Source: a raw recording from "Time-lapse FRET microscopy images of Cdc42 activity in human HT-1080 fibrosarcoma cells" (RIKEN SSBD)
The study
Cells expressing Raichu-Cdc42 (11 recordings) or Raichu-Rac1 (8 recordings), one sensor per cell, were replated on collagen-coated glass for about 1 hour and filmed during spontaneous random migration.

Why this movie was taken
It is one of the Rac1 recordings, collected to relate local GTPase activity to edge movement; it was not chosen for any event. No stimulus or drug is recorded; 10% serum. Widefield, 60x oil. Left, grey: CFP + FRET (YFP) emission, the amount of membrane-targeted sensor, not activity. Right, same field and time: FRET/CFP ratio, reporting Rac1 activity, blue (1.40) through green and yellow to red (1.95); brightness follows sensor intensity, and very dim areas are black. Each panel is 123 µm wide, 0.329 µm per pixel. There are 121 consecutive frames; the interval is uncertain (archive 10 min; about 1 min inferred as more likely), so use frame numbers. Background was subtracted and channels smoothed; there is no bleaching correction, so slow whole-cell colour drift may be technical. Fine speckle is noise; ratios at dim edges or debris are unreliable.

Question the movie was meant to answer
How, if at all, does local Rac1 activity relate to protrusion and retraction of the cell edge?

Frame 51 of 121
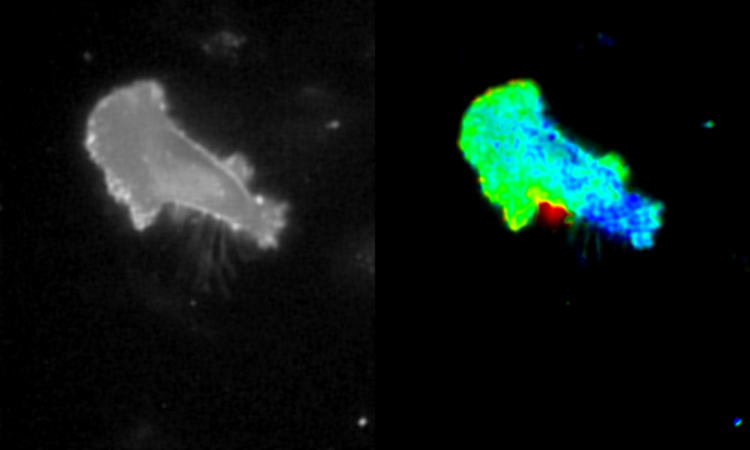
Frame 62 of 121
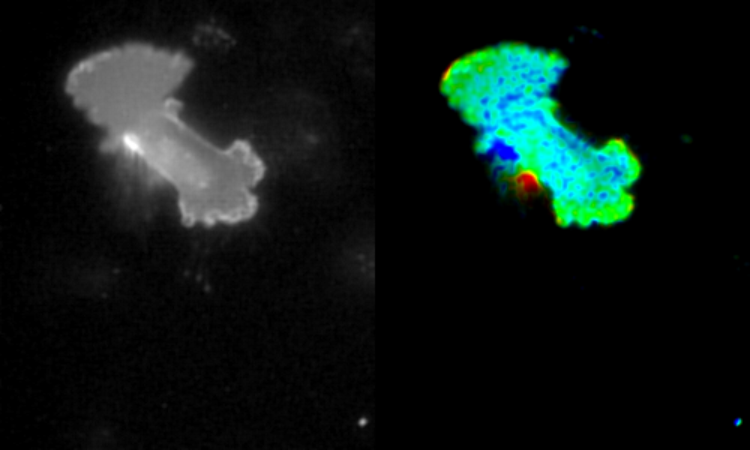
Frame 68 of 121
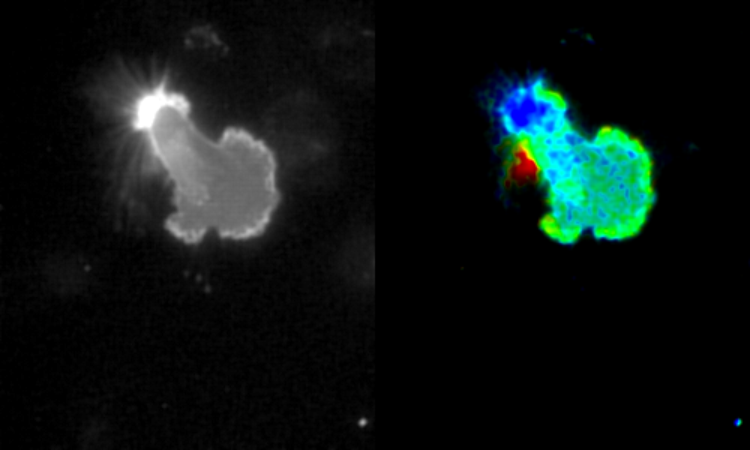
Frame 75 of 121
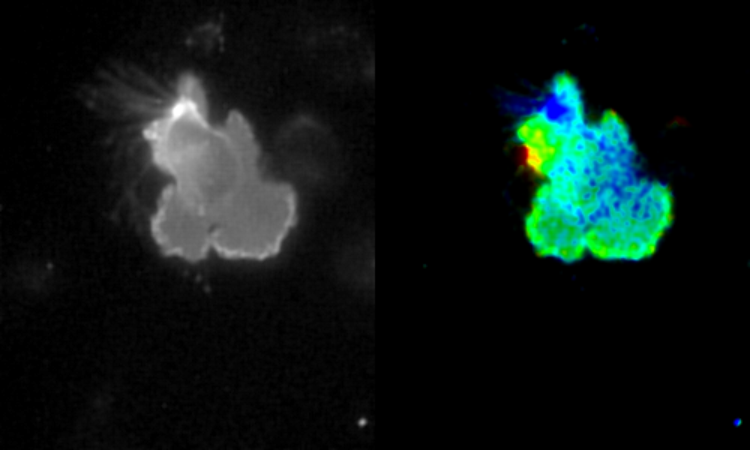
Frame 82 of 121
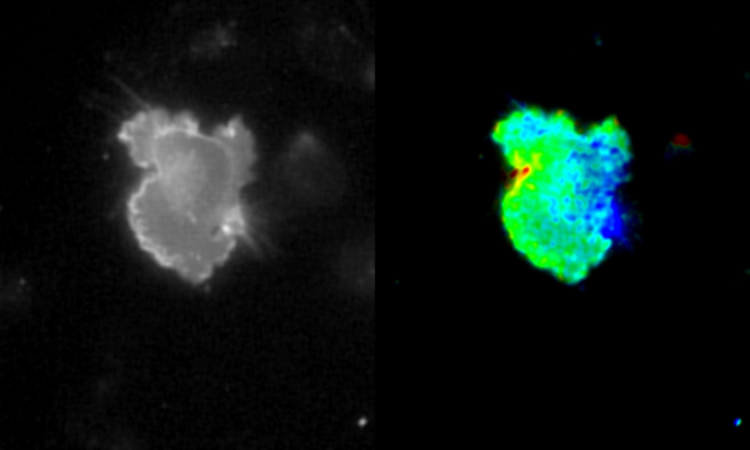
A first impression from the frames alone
Major lobe collapses may travel clockwise round the cell, returning to the same sector about every 29 frames. Seen, by eye: successive collapses fall near 4 o'clock (51-53), 7-8 (60-62), 11 (66-68), 1-2 (73-75), 4 (80-82), 7-8 (90-91), 10 (95-97), 12 (98) and 2-3 (104-106). Sectors repeat at similar intervals: 53 to 82, 62 to 91, 68 to 96, 75 to 105. The lower-side loss at 117-121 roughly fits a third pass. The notes call these unpredictable reversals. Exceptions are the collapse near 2-3 o'clock at 85-86 and the upper side lobe at 111-113, and frames 1-50 show no clear rotation. Established: lateral and rotating actin or GTPase waves occur in some spreading cells. Inference: a slow circumferential wave of inactivation or contraction, with a refractory zone behind it, could set the order. The pattern was found after the fact and positions are approximate.

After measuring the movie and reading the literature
Edge collapses circle one cell for a while
In one of four crawling cancer cells examined, the place where the edge collapses moved clockwise about one and three-quarter turns, but it ran the other way at other times and its roughly 30-frame return is not firmly beyond chance, so this fits known sideways-moving edge waves better than a clock.

HT-1080 cells on collagen push out broad lobes and abruptly pull them in. The first reader proposed that the large collapses march clockwise and return to each sector about every 29 frames from frame 51 to the end.

First, what counts against this. Return to the same sector peaks at lag 29, but the peak is not secure once the window may be chosen freely (p=0.09), and 0 of 3 other cells show it. Shuffled event order is significant only for the run picked after the fact. The last collapse, counted as a third pass, slides counter-clockwise, and frames 23-48 also run counter-clockwise, although neither stretch is significant by itself. Runs this long arise in random fields with the same correlations (p=0.41), though that test finds a planted wave less than half the time.

What remains is a real clockwise run in frames 51-106. Eight of nine steps between measured collapses are clockwise, and retraction phase advances 1.77 turns over frames 47-105. The handedness beats surrogates after scanning windows (p=0.007, about 0.03 for four cells), and does not depend on the chosen centre. The edge Rac1 ratio shows the same handedness. One of four cells passes this test after correction; cell07 circulates the other way, cell01 more weakly, and cell08 not at all.

The simplest account is lateral propagation of protrusion, with retraction following, in either direction (inference, about 65%). Lobes collapsing in turn by chance is the main rival (about 28%).

Rac1 does fall locally before lobes collapse: in 67 of 69 collapses across four cells, against 33-59% of non-collapsing edge samples. This does not show that a Rac1-inactivation wave drives the order, because across the whole edge Rac1 trails edge motion by about 1-3 frames in all four cells. RhoA, myosin and adhesion were not imaged, and no refractory zone was tested.

The matched paper, PMC4669460, already reports wave-like lateral propagation of protrusion in cells moving back and forth, and edge motion preceding Rac1 and Cdc42 activity. Waves around the circumference of other cells are also known. The passages I read contain no ordered circuit of collapses, but I could not see the figures, which may plot it. What is left as new is one clear circuit in one cell: a new case of a known kind.

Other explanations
1. Lobes collapsing in turn under area conservation, clockwise by chance (about 28%). For: best lag-15 match is 170 deg away; event order not significant outside the chosen run; recurrence scan p=0.09; run length ordinary. Against: the protrusion zone slides clockwise from about frame 65 to 93, and the scan-corrected index is p=0.007.
2. A circumferential Rac1-inactivation wave with a refractory zone, keeping a 29-frame clock (about 5%). For: Rac1 falls before collapse beyond non-collapsing controls. Against: phase direction and speed change within the movie; across the whole edge Rac1 trails edge motion by about 1-3 frames in 4 of 4 cells; recurrence not secure and absent in 3 of 3 other cells. No direct test of a refractory zone was run.
3. Artefact of projection, averaging or excerpting (about 2%). Polar binning about a centroid did not create the run: four other centres give 0.78-0.80, and the events are visible in raw frames. Excerpting could inflate it: the window 51-121 was chosen from the same movie, which is why scanned p values are given. Widefield images do not show height. The bright red patch biased the unmasked Rac1 map and was masked.

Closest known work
Nearest: PMC4669460 (opened, passages). Same: cell line, sensors, wave-like lateral protrusion, edge motion ahead of Rac1. Left as new: a 1.77-turn circuit of the collapse zone in one cell, with apparent reversals; not found in the passages read.
PMC3914813 (opened, passages): cites lateral waves around the circumference of spreading cells (Döbereiner 2006), bulges travelling either way along the edge (Machacek and Danuser) and a lamellipodium circling a Drosophila cell after PAK3 depletion; expects its excitable model to give waves circling the periphery. Differs: other cells, no Rac1 reading.
PMC3086868 (opened, passages): travelling protrusion waves in keratocytes on high adhesion, periods 100-400 s. Differs: along a leading edge, not a circuit.
PMC8942371 (opened, passages): Rac1 levels around local protrusion and retraction. Differs: reports a Rac1 peak at maximal retraction; no circumferential order.
PMC7380942 (opened with a word search returning only a methods passage; otherwise abstract): Rac1/RhoA waves linking front and rear. Differs: no cell-circling collapse order seen in the abstract.

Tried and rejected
First masks included retraction fibres and, in cell07, a neighbour; the threshold was tightened. Event-order permutation on the whole movie: no signal. Same-sector recurrence: no secure signal after a window scan. Longest handed run: no excess (main p=0.41, cell08 0.80, cell07 0.19, cell01 0.11), with measured power of only 0.21-0.44, so it cannot exclude a wave. The unmasked Rac1 map in the main movie is contaminated by the bright red patch. Searches for rotating lamellipodium waves returned no direct match; the search limit was then reached. PMC2582954, tried from memory, was unrelated.

